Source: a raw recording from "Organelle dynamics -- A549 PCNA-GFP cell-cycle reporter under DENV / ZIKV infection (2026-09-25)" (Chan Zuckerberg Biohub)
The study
Live A549 human lung adenocarcinoma cells, endogenously tagged with PCNA-GFP, were left uninfected or infected with Dengue or Zika virus at MOI 5 (70,000 cells seeded per well) and imaged in 3D on the mantis correlative label-free and light-sheet microscope. With this marker, 33 fields were filmed per condition.

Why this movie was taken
It is one field of the uninfected control, well C2, a reference for the infected wells; it was not chosen for any event. Left panel: fluorescence, white = PCNA-GFP, a reporter of S-phase DNA replication foci. Right panel: label-free phase of the same field, one plane. 91 frames, 30 min apart, from 3 h to 48 h after the other wells were infected; 0.227 µm per pixel. The fluorescence is a projection that may not span the cells' whole depth, reduced in size, at gamma 0.55 and fixed contrast, so the brightest parts can saturate. Bleaching, drift and focus are uncorrected. No channel reports infection; the machine-predicted nucleus and membrane channels are not shown. Fields of one well can overlap, so they are not independent replicates.

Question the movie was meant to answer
Without virus, how do the PCNA signal, the nuclei and the cells' number and appearance behave over about 45 h?

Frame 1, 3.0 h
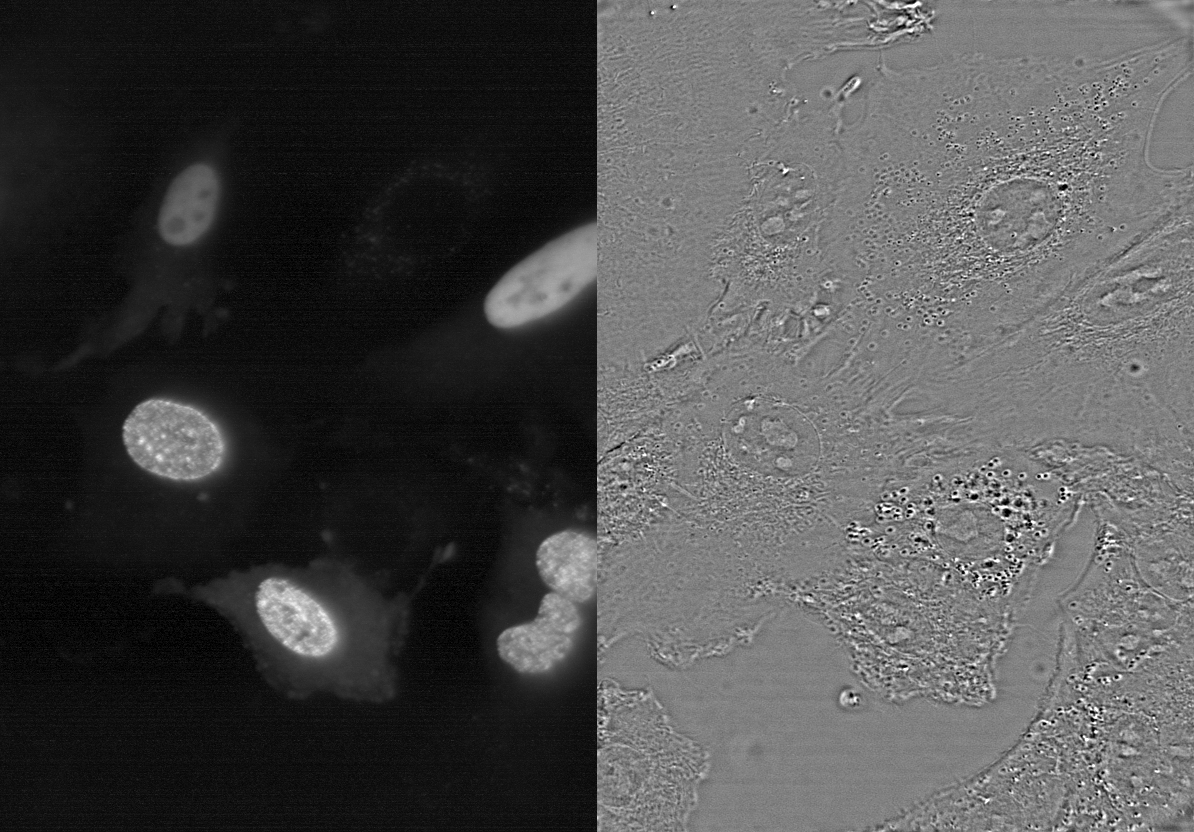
These are adherent A549 lung carcinoma cells, a p53-wild-type epithelial line, with PCNA-GFP reporting on the replication machinery. PCNA is a ring-shaped clamp that encircles DNA and holds polymerases at the fork. It is diffuse in the nucleus in G1 and G2, but in S phase it gathers at replication sites, and from other work the pattern runs from many fine foci early, to the nuclear and nucleolar rims, to a few large foci late. This uninfected well shows the cycling, movement and survival against which Dengue or Zika effects would be judged.

The cells are out of step with one another. The central-left nucleus is replicating, with a PCNA-lined rim and larger internal clumps that suggest mid to late S. The smaller nucleus below it is densely speckled, probably earlier in S, and the two touching nuclei near the edge are also granular. Two smooth nuclei with dark nucleoli are in G1 or G2; one frame cannot say which.

Several flat, spread cells, including the one packed with dense granules (probably lipid droplets or other vesicles), have clear nuclei in phase but almost no PCNA signal. They may be out of cycle, or may lack the tag. Open substrate leaves room to spread, and no cell is in mitosis.

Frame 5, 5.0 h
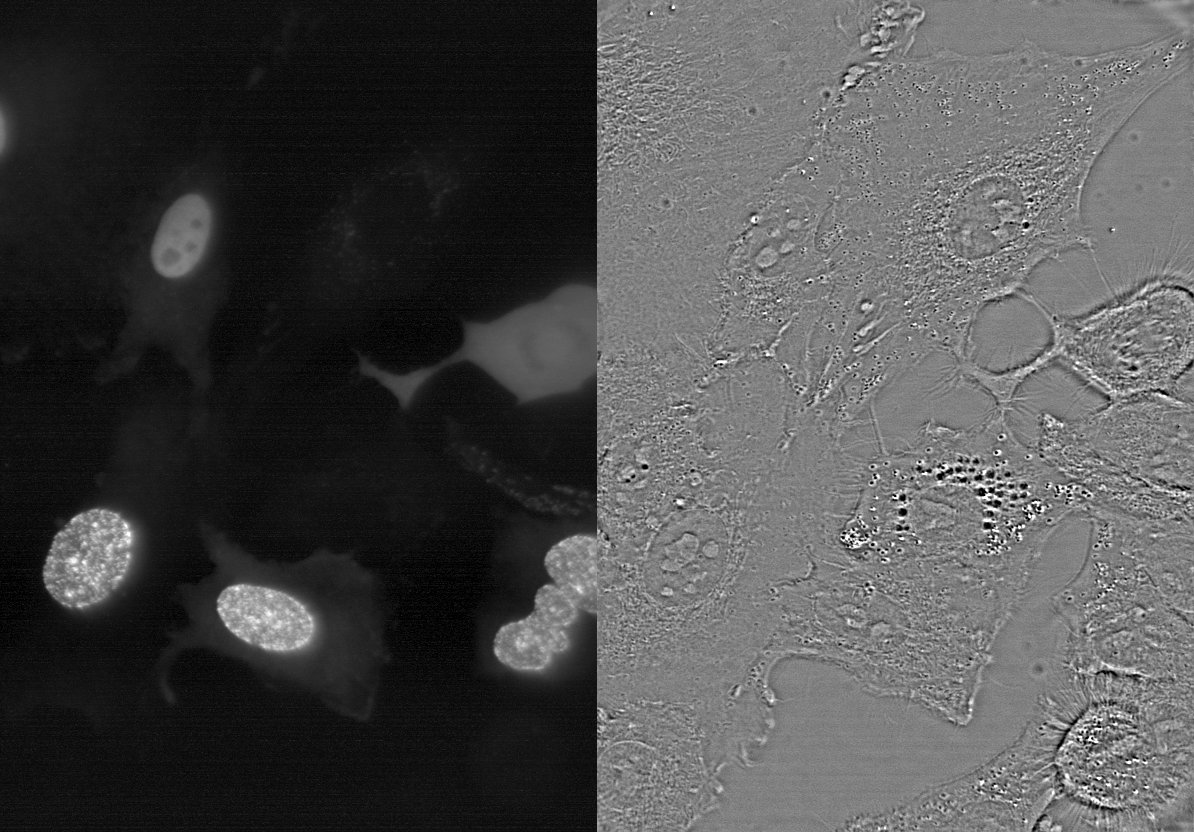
The smooth-nucleus cell at the edge was in G2 and has entered mitosis, which settles its phase. Its PCNA stayed nuclear until 4.0 h, then filled the whole cell by 4.5 h, as expected when the nuclear envelope breaks down and the unbound clamp escapes. By 5.0 h the cell is pulling in its margins, leaving thin arms and retraction fibres still attached to the substrate and opening gaps beside its neighbours.

Near the lower edge, a PCNA-dark cell has also contracted into a rounded body fringed with retraction fibres, probably mitotic too. If so, its darkness reflects missing or weak tag rather than cell-cycle exit.

The two central replicating nuclei remain in S phase. The larger one travels and turns while its foci become more distinct; the smaller one stays densely speckled. The upper smooth nucleus is unchanged, so G1 or G2 stays open. The "two touching nuclei" show at least three lobes with similar speckling, probably a multilobed or multinucleate cell.

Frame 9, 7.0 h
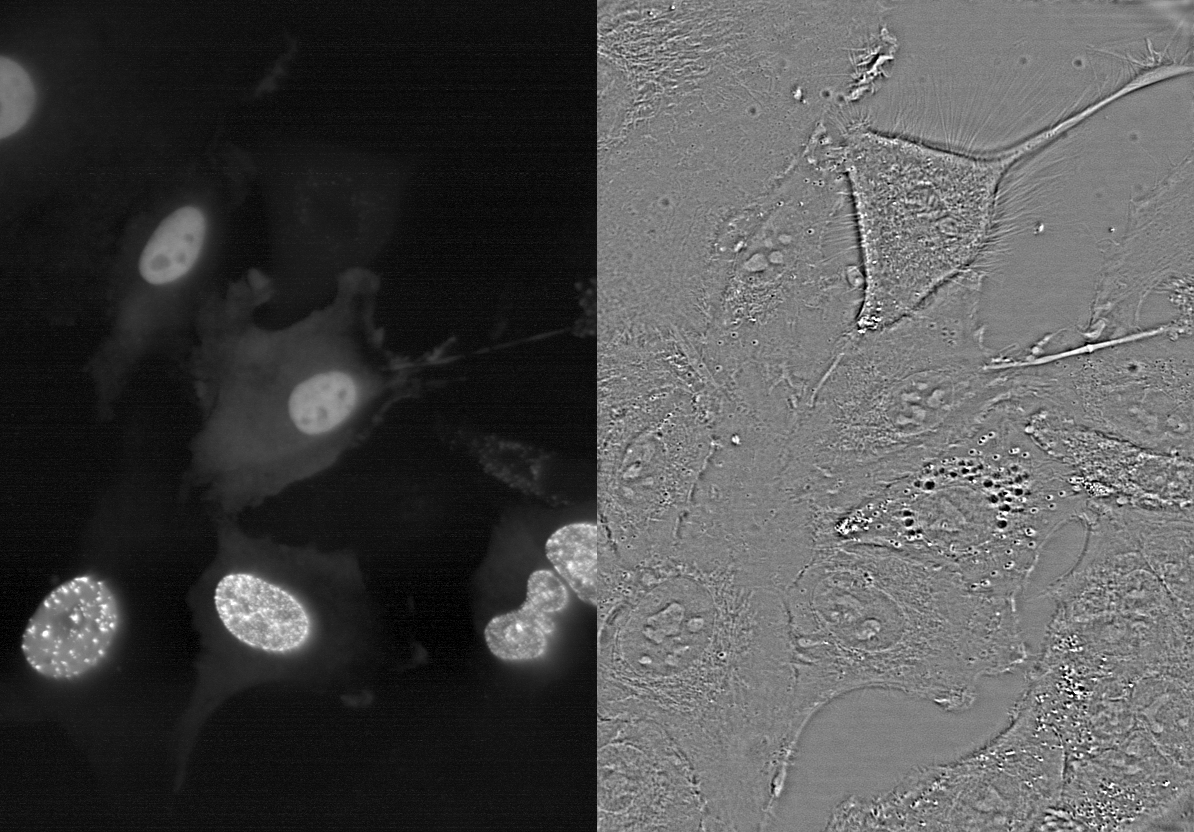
The dividing cell has left mitosis, and one daughter is now in G1. By 5.5 h its PCNA is concentrated in a small re-formed nucleus, showing that the envelope has closed and import has resumed. The daughter crawls away elongated and covered in blebs, probably cortex pushed out by pressure before actin re-anchors the membrane. Blebbing fades by 6.5 h as the cell spreads, while its nucleus enlarges and nucleoli reappear. A thin strand runs to the edge, perhaps a remaining bridge to a sister outside the field.

The large replicating nucleus moves into late S: its dense clumps resolve by 7.0 h into fewer bright foci on a smoother background, as expected when only late-replicating heterochromatin remains. The smaller nucleus keeps its dense pattern, with a clearer rim.

The rounded PCNA-dark cell has re-flattened, probably after dividing. A second PCNA-dark cell contracts abruptly after 6.5 h onto retraction fibres, probably entering mitosis, which strengthens the missing-tag explanation.

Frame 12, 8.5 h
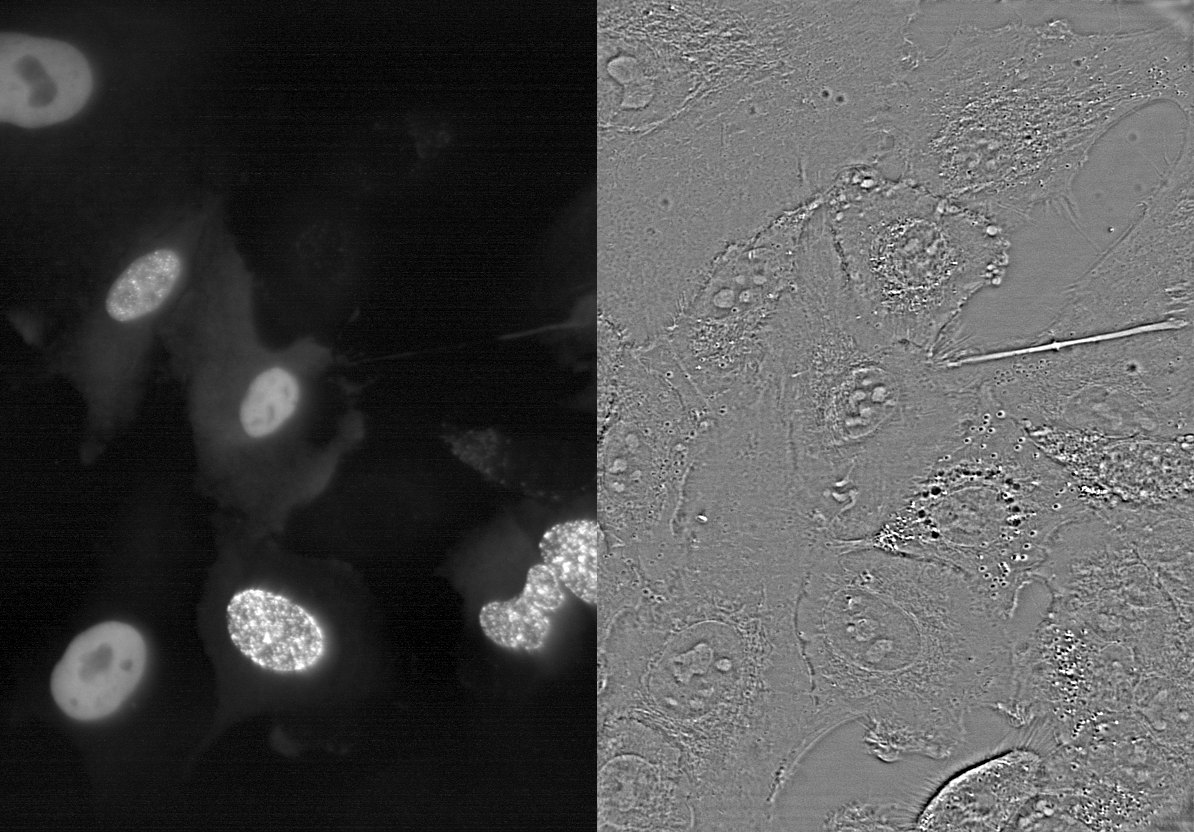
Two S-phase boundaries are crossed here. The large replicating nucleus finishes S phase between 7.0 and 7.5 h: its last bright foci disappear and PCNA becomes smooth, as expected when the clamps are unloaded from completed replication sites. It is now in G2. The upper smooth nucleus does the opposite, staying even through 8.0 h and turning finely granular by 8.5 h, so it had been in G1 and is now loading PCNA at early origins. The smaller central nucleus and the multilobed one stay in S, their foci growing coarser and more distinct; matching patterns across the lobes fit a shared cytoplasm. The new daughter remains smooth, in G1.

The contracted PCNA-dark cell has probably divided: by 7.5 h two flat cells with faint nuclei occupy its site, and one still blebs at its free edge. This supports missing tag over cell-cycle exit. Another dark cell at the lower edge draws in by 8.5 h, possibly entering mitosis.

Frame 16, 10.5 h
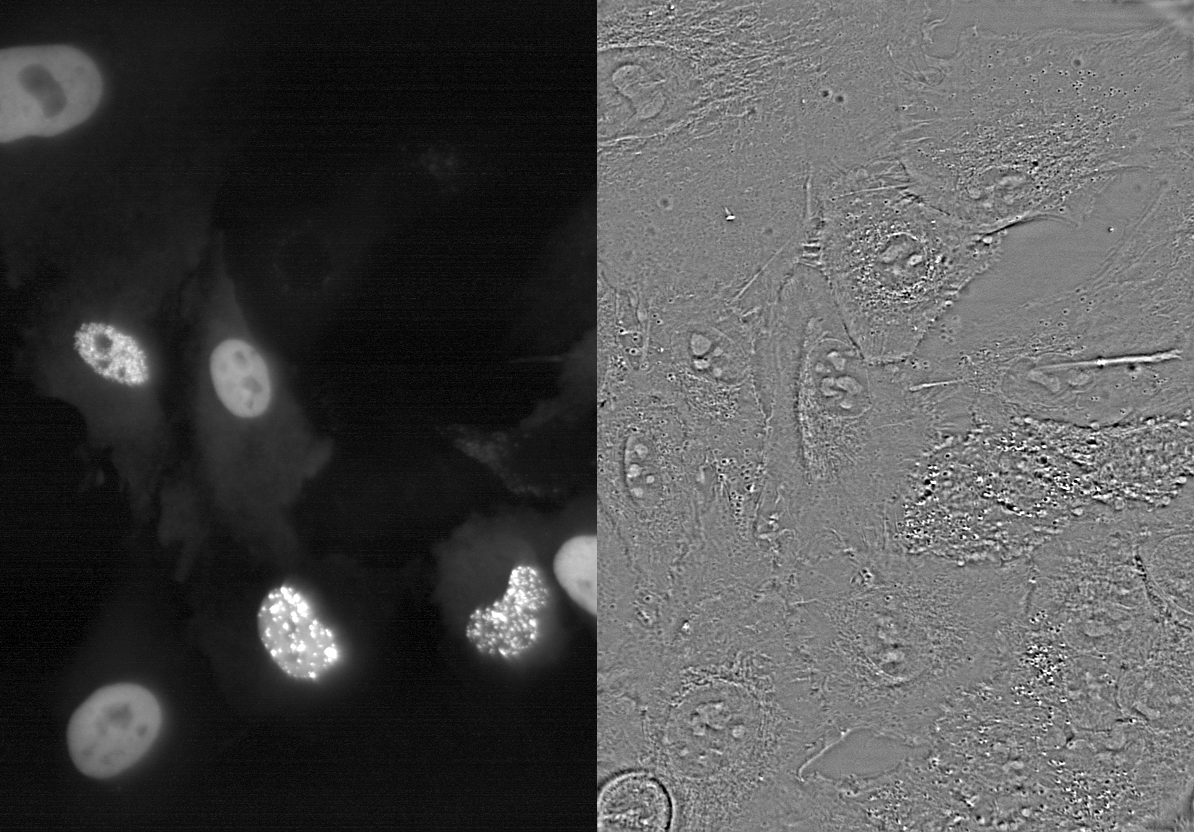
The smaller central nucleus passes from mid to late S. Its dense foci coarsen until 10.0 h, then resolve by 10.5 h into separate large foci on a smooth background, as expected when only late-replicating chromatin still holds PCNA. The upper nucleus that had just begun replicating brightens into many foci by 9.0 h, sparing its nucleoli, consistent with more origins firing. The new daughter and the large G2 nucleus stay smooth.

The edge lobe of the "multilobed" nucleus turns smooth between 9.0 and 9.5 h while the other two stay speckled, so it probably belongs to a separate cell, now in G2, and my shared-cytoplasm reading was wrong.

The droplet-rich, PCNA-dark cell divides: flat at 9.0 h, rounded on retraction fibres at 9.5 h, two faint bodies at 10.0 h, re-spreading by 10.5 h. This shows directly that weak signal need not mean cell-cycle exit. Another dark cell has rounded at the lower edge, probably entering mitosis.

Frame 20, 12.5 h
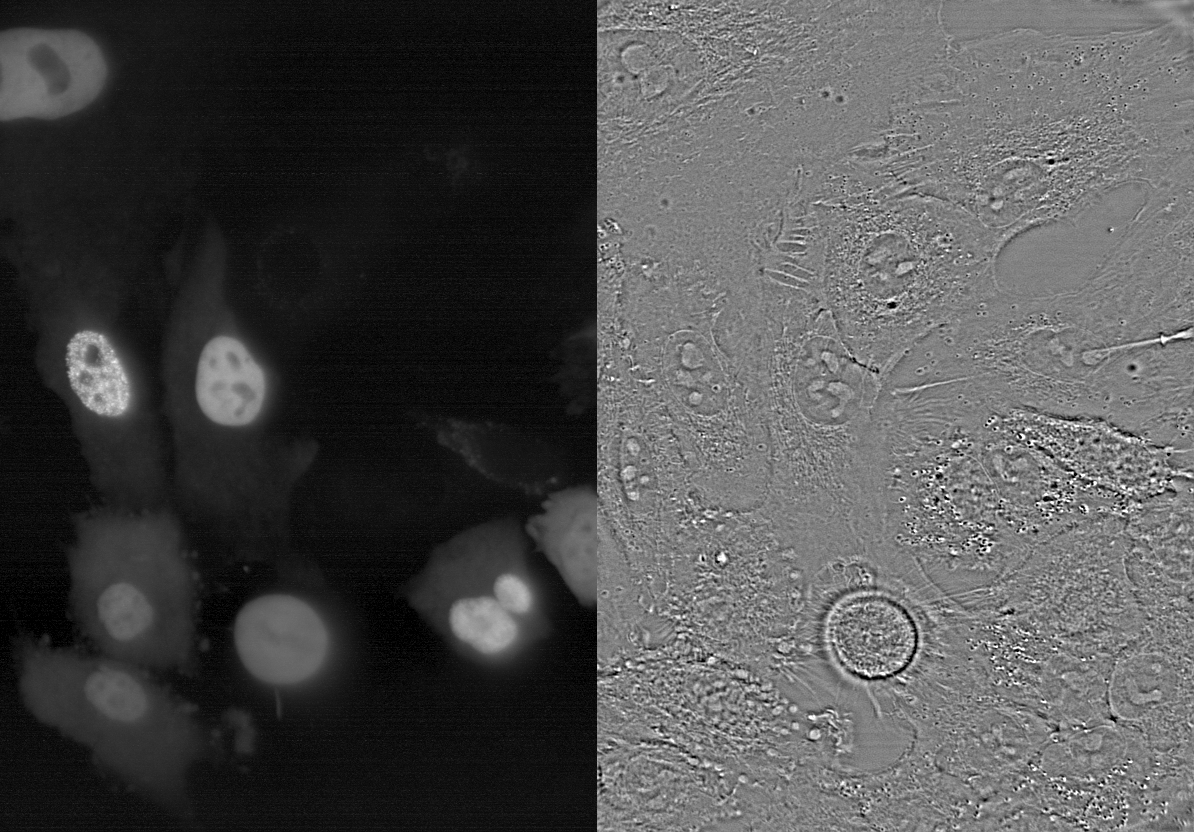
Several PCNA-tagged cells go from G2 into mitosis, and two finish it. The smooth lower-left nucleus is confirmed as G2: its PCNA is nuclear at 11.0 h, fills the cell at 11.5 h, and by 12.0 h lies in two blebbing bodies. By 12.5 h each re-spreading daughter has a small nucleus re-importing the clamp. The edge cell has lost nuclear confinement and rounded by 11.0 h, under two hours after its foci vanished, and is blebbing by 11.5 to 12.0 h, supporting my correction that it was separate.

The small central nucleus keeps only a few weak foci at 11.0 h, is smooth by 11.5 h, and its cell is rounded with dispersed PCNA at 12.5 h. A faint darker band is probably the metaphase plate excluding the clamp. Its visible G2 is only 0.5 to 1.5 h, unless replication continued below detection.

The two remaining lobes lose their foci together by 11.5 h within one cell outline, so these two probably do share a cytoplasm. The upper replicating nucleus stays in S, while the nucleus of its smooth neighbour, the daughter born at about 5 h, enlarges.

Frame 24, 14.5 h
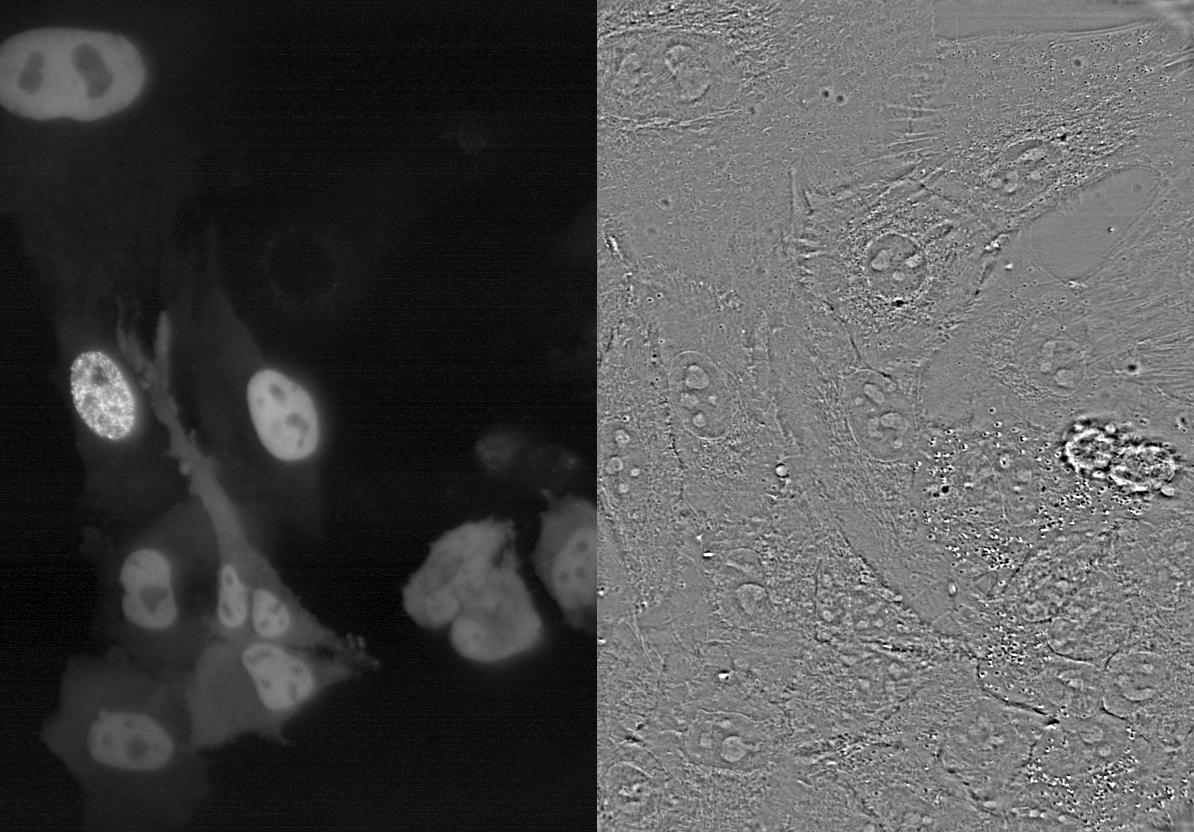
Two tagged cells complete chromosome separation, one with an abnormal nuclear outcome. The central metaphase cell splits into two blebbing daughters by 13.0 h, and both are importing PCNA and re-spreading by 13.5 h. One daughter re-forms a dumbbell-shaped nucleus that narrows into two lobes by 14.5 h while the cell stretches a long process between its neighbours. Probably a lagging or bridged chromosome group was enclosed unevenly, although pulling on a soft new nucleus could also do it; a thin link may remain.

The two-lobed cell disperses PCNA from both lobes and rounds as one body at 13.0 h, confirming a shared cytoplasm. By 13.5 h it is separating into two irregular bodies, still with weak nuclear contrast at 14.5 h, so re-import appears slower.

A PCNA-faint cell beside the droplet-rich cells rounds by 14.0 h and divides by 14.5 h. The earlier daughters' nuclei enlarge in G1, while the upper replicating nucleus remains in S after about six hours.

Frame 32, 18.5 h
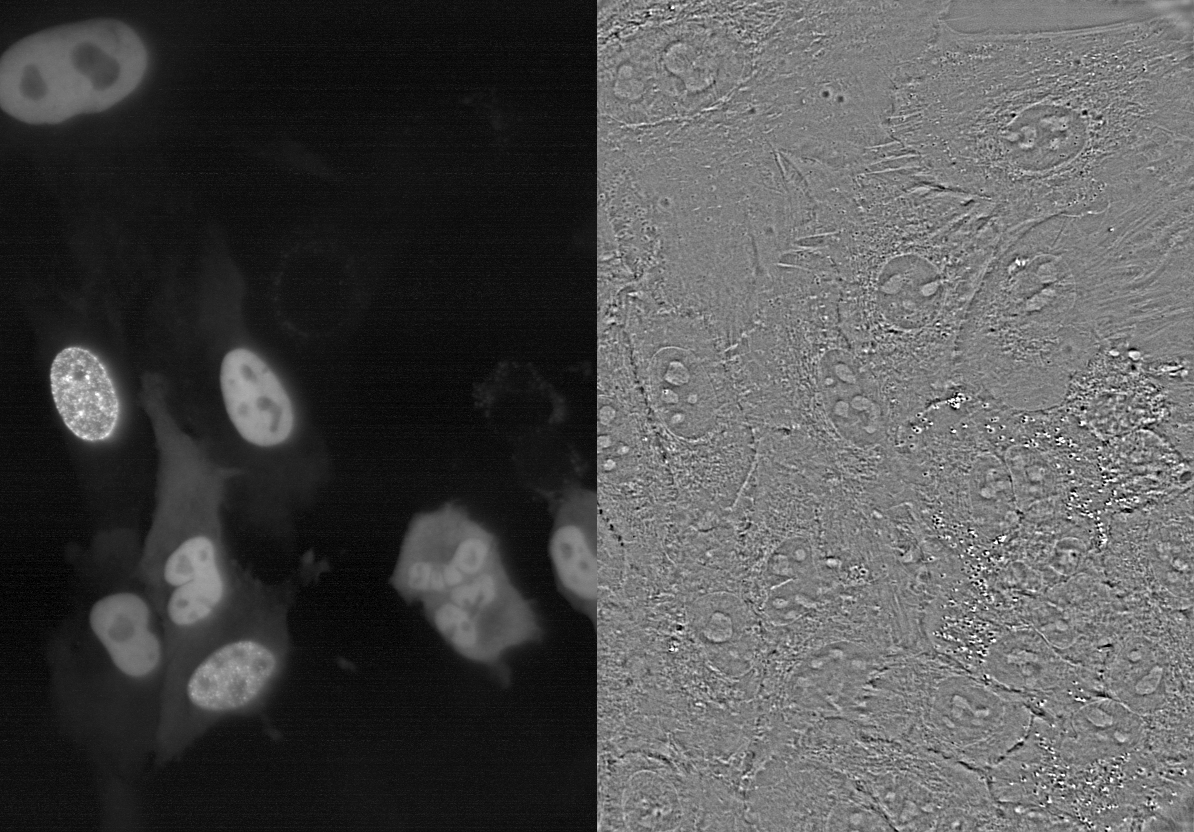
A young daughter starts a new round of replication. The nucleus below the two-lobed one, its sister from the 13.0 h division, is smooth through 18.0 h and finely speckled at 18.5 h, so PCNA is loading at early origins after a G1 of only about 5.5 h. The two-lobed sister is still smooth. Its lobes are visibly joined by 16.0 h and fold together over a broader link, so it is one misshapen nucleus rather than a pair pulling apart.

The formerly two-lobed dividing cell near the edge now lies as two bodies pressed together, each with several small, unequal nuclear lobes. A notch in the outline and a thin boundary separate the two groups of lobes until about 18.0 h; by 18.5 h the bodies overlap too closely to show it. They are probably two sister cells, though complete cytokinesis is not proven. Lobed nuclei in both suggest multipolar or faulty segregation, or poor envelope assembly. The nuclei now stand out more clearly, but much PCNA is still cytoplasmic, so import remains slow or incomplete.

The upper nucleus is still replicating after about ten hours, its foci now more distinct. The PCNA-faint daughters re-flatten, while one tagged daughter leaves the field, a loss by movement rather than death.

